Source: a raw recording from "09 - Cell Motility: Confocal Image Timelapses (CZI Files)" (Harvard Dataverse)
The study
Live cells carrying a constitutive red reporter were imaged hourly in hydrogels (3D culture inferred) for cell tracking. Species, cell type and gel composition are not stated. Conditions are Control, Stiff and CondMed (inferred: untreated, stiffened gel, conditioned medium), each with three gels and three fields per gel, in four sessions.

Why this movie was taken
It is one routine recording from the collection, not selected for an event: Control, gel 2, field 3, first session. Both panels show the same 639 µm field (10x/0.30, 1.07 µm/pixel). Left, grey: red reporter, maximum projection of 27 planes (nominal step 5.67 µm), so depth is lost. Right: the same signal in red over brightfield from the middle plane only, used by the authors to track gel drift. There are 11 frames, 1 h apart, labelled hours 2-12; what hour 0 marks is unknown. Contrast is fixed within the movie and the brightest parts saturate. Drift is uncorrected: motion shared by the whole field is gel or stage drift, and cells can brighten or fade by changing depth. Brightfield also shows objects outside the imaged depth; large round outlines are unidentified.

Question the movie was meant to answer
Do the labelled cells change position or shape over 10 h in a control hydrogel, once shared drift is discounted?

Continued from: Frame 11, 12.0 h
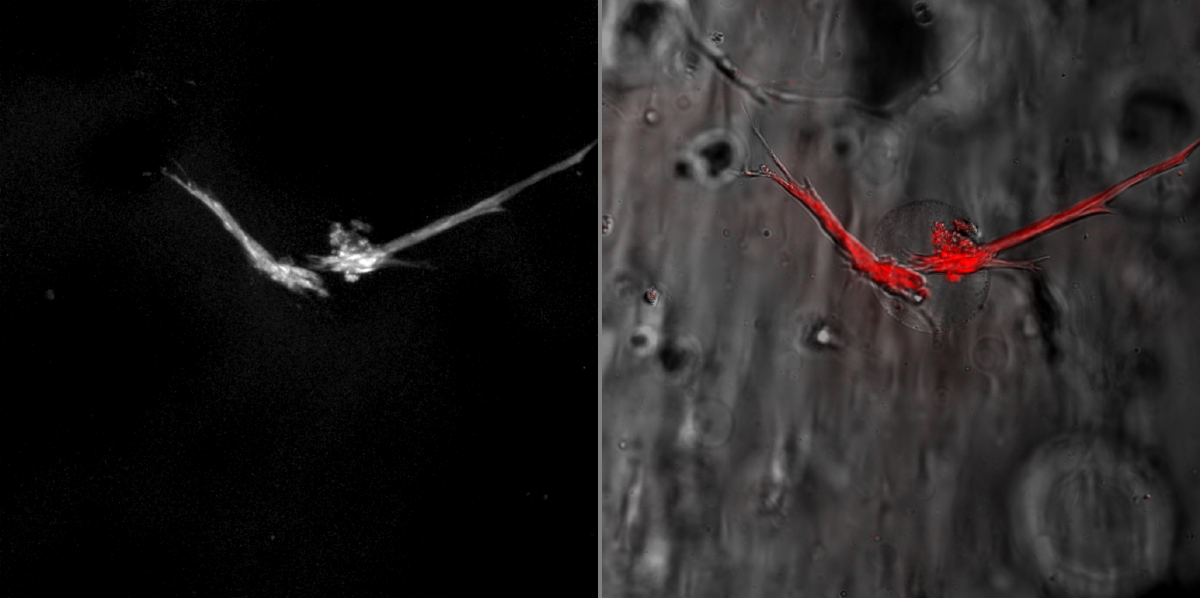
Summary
Two elongated, reporter-filled cells, or small cell groups, hold long processes in an untreated hydrogel and remodel their edges while their bodies stay put. In other 3D matrices, such cells extend actin-based protrusions, engage the matrix through adhesions, and are limited by whether the nucleus fits through the pores or the matrix is digested [PMC6158345]; none of this is labelled here. At 2 h both are already polarised, their bodies beside each other at a round outline and their long processes pointing apart. From 3 to 5 h the first cell's outer reporter breaks and by 6 h it refills around an anchored tip. Its inner taper shortens gradually, mostly between 4 and 7 h, and stays blunt. At 7-8 h the second cell's body and near shaft turn dim and hazy as the field's focus shifts, then recover by 9 h in the same arrangement, so the cell did not lyse. A side prong on its long shaft separates at 8-9 h, lengthens to 11 h and falls back at 12 h. The first cell's straight side strand, present from 2 h, thickens from 10 h. The cells are probing without travelling, probably held by adhesion, balanced traction or a confining mesh.

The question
Largely answered for these two cells. Once shared drift of up to about 4 µm is removed, neither labelled body is displaced by more than about 1 µm from 2 to 12 h, and the round outline stays fixed with them. Shape does change: the first cell's inner end is about 20 µm shorter at 12 h than at 2 h, its side strand becomes thicker, and the second cell's short branch keeps its outline but loses much of its reporter after 9 h. The side prong's last advance and the gap in the outer reporter reverse. Movement in depth cannot be judged from a projection, hourly frames miss faster protrusion cycles, and one process leaves the field. Two cells in one field cannot represent the control condition.

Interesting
First, the second cell's dimming at 7-8 h is graded: its body and near shaft keep roughly a fifth of their signal and its far shaft about 60%. A static particle changes focus in the same two frames, so a depth or optical cause is likely, with fairly high confidence; how it spared the first cell is unclear. Inspecting the 27 planes would show whether the body left the sampled depth, and a viability dye would test membrane integrity.

Second, the first cell's straight side strand holds from 2 to 12 h with little reporter, then thickens from 10 h and gains a fine thread at its tip at 12 h. It could be a stabilised, slowly growing protrusion, or a retraction fibre or matrix track seen with better contrast; confidence is low. Live actin and membrane labels, with adhesion staining afterwards, would distinguish them.

Third, the lobed clump beside the second body keeps its beads for 10 h, even while that body blurs. It could be a separate compartment, such as fragments or another cell, or part of the same cell at another depth; confidence is low. Depth-resolved planes, nuclear and membrane dyes, annexin V and photobleaching of one lobe would test identity and continuity.

